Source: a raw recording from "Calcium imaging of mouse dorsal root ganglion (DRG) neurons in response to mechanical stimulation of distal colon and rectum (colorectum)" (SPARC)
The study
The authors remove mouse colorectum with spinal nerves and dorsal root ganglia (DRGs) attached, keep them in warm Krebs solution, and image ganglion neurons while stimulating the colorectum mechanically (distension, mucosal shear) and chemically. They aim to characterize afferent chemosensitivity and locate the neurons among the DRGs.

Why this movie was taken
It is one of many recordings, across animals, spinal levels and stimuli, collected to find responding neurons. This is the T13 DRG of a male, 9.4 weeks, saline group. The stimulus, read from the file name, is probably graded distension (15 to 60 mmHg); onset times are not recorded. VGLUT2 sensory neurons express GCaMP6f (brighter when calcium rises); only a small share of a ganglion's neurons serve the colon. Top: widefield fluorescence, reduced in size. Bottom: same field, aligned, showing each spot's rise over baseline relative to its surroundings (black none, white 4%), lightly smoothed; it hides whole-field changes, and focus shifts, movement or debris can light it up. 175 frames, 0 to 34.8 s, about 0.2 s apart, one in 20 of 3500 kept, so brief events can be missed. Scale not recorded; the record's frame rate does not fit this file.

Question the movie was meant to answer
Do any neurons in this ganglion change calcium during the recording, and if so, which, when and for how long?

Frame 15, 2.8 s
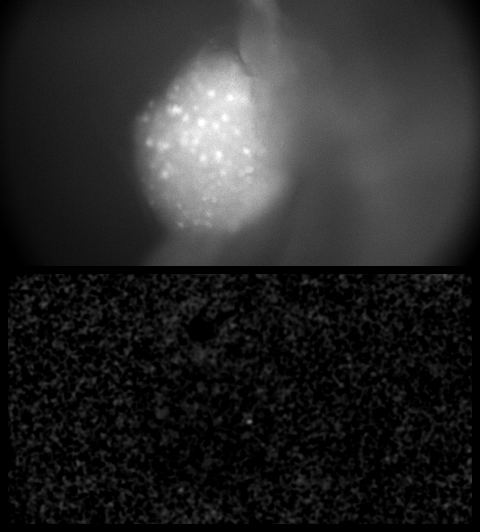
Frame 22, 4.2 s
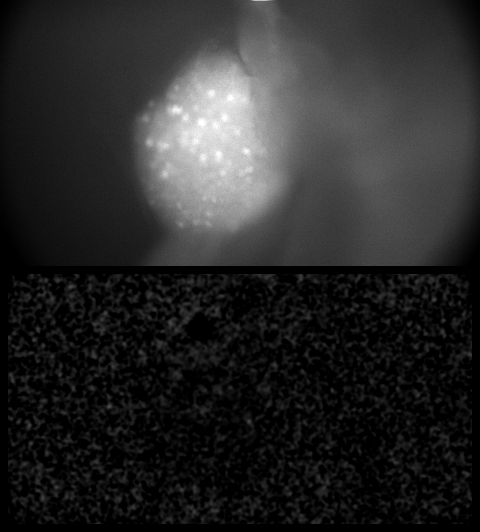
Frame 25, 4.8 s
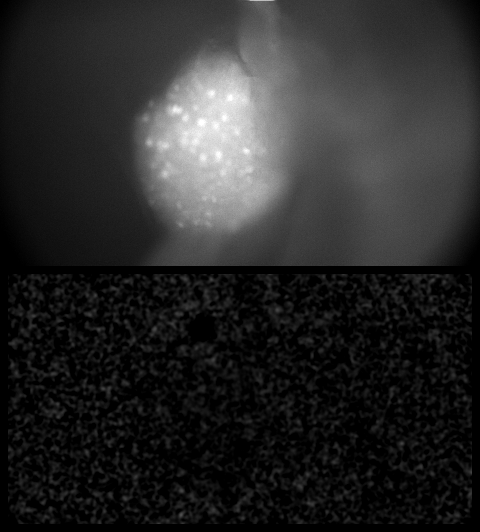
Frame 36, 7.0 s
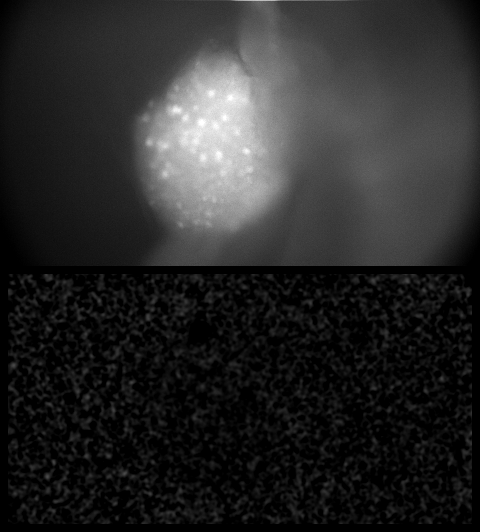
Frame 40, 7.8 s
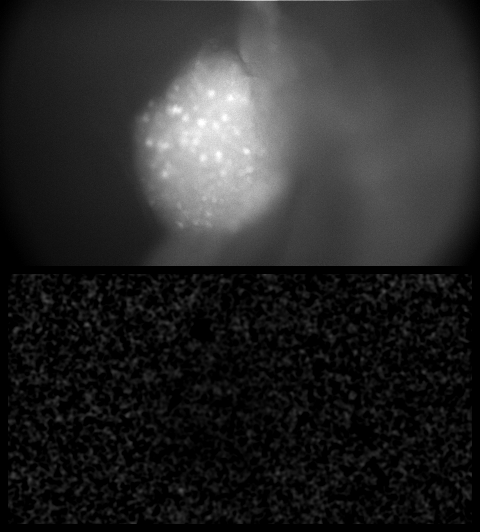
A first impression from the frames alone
One neuron ramps its calcium for about 8 s, then holds a plateau with almost no recovery for over 20 s. Frames: the site goes from below baseline to a soma-sized rise at 9.8 s, in place. The notes measure about +20% by 10.2 s and still about +16% at 34.8 s. Every other responder recovers within seconds. Established: GCaMP6f in these somata recovers in 1 to 2 s after one spike, so a plateau needs continuing influx, store release or impaired extrusion. Inference: it could be tonic firing in a slowly adapting afferent, store-operated or TRP-type entry, mitochondrial release of a large load, or a failing cell. The accelerating ramp and near-flat top look more like a switch between two calcium states than summed sparse spikes. The change map largely hides this, because the baseline is drawn partly from the plateau, so automated searches could discard the largest response.

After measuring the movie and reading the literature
One ganglion neuron brightens slowly and stays bright
In a mouse sensory ganglion still wired to the gut, one of about 84 measured spots, probably a large cell, slowly brightened over about 8 seconds of file time, starting before the first inferred gut stretch, and then faded by only about a fifth without reacting to the later stretches.

First, the limits: there is no calcium-insensitive channel, no spike record, no logged stimulus time and no documented recording order, so cause and mechanism are untested.

What is seen is one site out of 84 in this T13 ganglion, probably a large neuron at the upper pole. It rises about 19% over its surroundings, leaving baseline at 2.8-3.6 s, passing half at 8.0 s, peaking at 12.4 s and keeping 79% at the end. The surroundings only bleach, six control sites are flat, sharpness is constant, shifts are small, and no dark partner appears. Focus or movement is therefore unlikely.

The stimulus can be placed from tissue motion. Two of two sister distension movies shift in boxes starting near 7.8, 16.3, 24.8 and 33.3 s. This movie moves far less, and an edge detector finds nothing, but a template fits best at the same 7.8 s onset (p = 0.0005 at that onset, 0.019 over all onsets). That these boxes are the four pressure steps is inferred from the published protocol. The cell begins 4-5 s earlier, is 44% up at 7.6 s, and does not rise at three of three later steps. Extrapolating its growth before the step predicts slightly more than is observed during it, so no push from stretch is needed. Against this, its steepest segment and the end of its ramp fall at the first step, and a contribution is not excluded.

One other cell does something similar: in lyr2_1, (41,234) ramps from 5.8 s, is 40% up at 7.6 s, stays up about 17 s and returns to baseline, unrelated to tissue shift. Two falling cells I first counted are dropped because they correlate with movement. That leaves two cells in one mouse; the other animal's movie was untestable. In the shear movie the main cell sits steady at a middle level, against a strict two-state switch or a light-onset response, though focus differs somewhat there.

Could processing have made it? It was measured on the raw top panel, not the change map. Shrinking the image and keeping one frame in 20 cannot create an 8 s ramp, but can hide spikes between kept frames. The change map's baseline, by contrast, does understate the plateau, as the reader said. Widefield imaging mixes depths, so the percentage is diluted by background and cell depth is unknown.

The source text read does not describe it, and its 3%-in-200-ms rule would pass over it. The nearest report opened mentions large DRG cells fluorescing slowly, unrelated to treatment. What is left as new is a single timed example. At 50-60 frames/s durations lengthen 1.7-2 fold.

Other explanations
1. Slowly adapting distension response (14%). For: steepest part and end of ramp coincide with step 1; step times are inferred from motion, and a stimulus that did not move the tissue could start earlier. Against: starts 4-5 s before the first detected step, no reaction to three later ones, no acceleration beyond its own prior trend.
2. Focus or tissue movement (7%). Against: flat sharpness, small shifts, flat neighbours, no complementary loss. For: no reference channel; a particle or purely local dome is not formally excluded.
3. Failing or damaged cell (13%). For: near-monotonic rise, edge of a dissected ganglion. Against: slow decline, and a steady middle level in the shear movie (local contrast 4.5% at start, 18% plateau, about 10% in shear). One of three reference cells also differed there (12.2 to 9.9%), so focus differs somewhat, and recording order is undocumented.
4. Strict two-state switch, as the reader put it (2%). A two-slope line fits the ramp better than a logistic (AIC -655 vs -634) and a middle level is seen.
5. Excitation light coming on (4%). For: begins seconds into the file. Against: 1 of 84 sites does it, and not again in the shear movie.

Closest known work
Nearest: PMC7961361 (opened at passages): intact DRG explants, pirt-GCaMP3; Methods say large-diameter cells occasionally fluoresced in a slow cyclical manner unrelated to treatment and were left out. Same: slow, large, unrelated to treatment. Differs: cyclical, in passing, no traces in the passages read. New here: one timed trace of ramp and plateau set against inferred stimulus times in a gut-attached preparation.
PMC11017743 (opened at passages): ongoing firing holds DRG GCaMP6s above its lidocaine baseline; in vivo, inflamed.
PMC6625980 (opened at passages): spontaneous transients of 5.8 s on average, prolonged elevation after formalin.
PMC6513768 (opened at passages) and PMC7991386 (opened): same lab, evoked signals; raised baseline under stimulation above 0.5 Hz; no such plateau in the passages read.
PMC12140901 (opened at passages): clustered spontaneous firing after nerve injury only; here single cells.
PMC6529466 (opened at passages): spontaneous activity of DRG neurons next to an injured nerve; injury model, no matching plateau in those passages.
PMC13588332 (opened at passages): cold-evoked DRG calcium, nothing comparable found.
PMC11452489 (not opened, abstract): depolarization plateaus in cultured neurons.

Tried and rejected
Earlier I counted two falling cells, lyr1_1 (88,217) and lyr2_1 (185,195), as further slow events. Their traces correlate with tissue shift (-0.58/-0.57 and -0.37/0.60), against 0.02/-0.19 for (41,234); they keep falling after alignment but are no longer counted.
lyr1_1 as a simultaneous second focal plane: no alignment better than chance (0.42, against 0.44 for a flipped view of the same field), light fluctuations uncorrelated. Shifts of about 28 px in a check are meaningless (error 0.97). In the shear movie some hits are pump motion at the edge, and row-15 hits are border effects. L1 movie: hits lie in dim background or on dust-like spots. An edge detector found no steps in the main movie; only template fitting did. A temporal wave inside the soma: none beyond noise. Searches on slow DRG calcium plateaus and clearance gave no direct match.

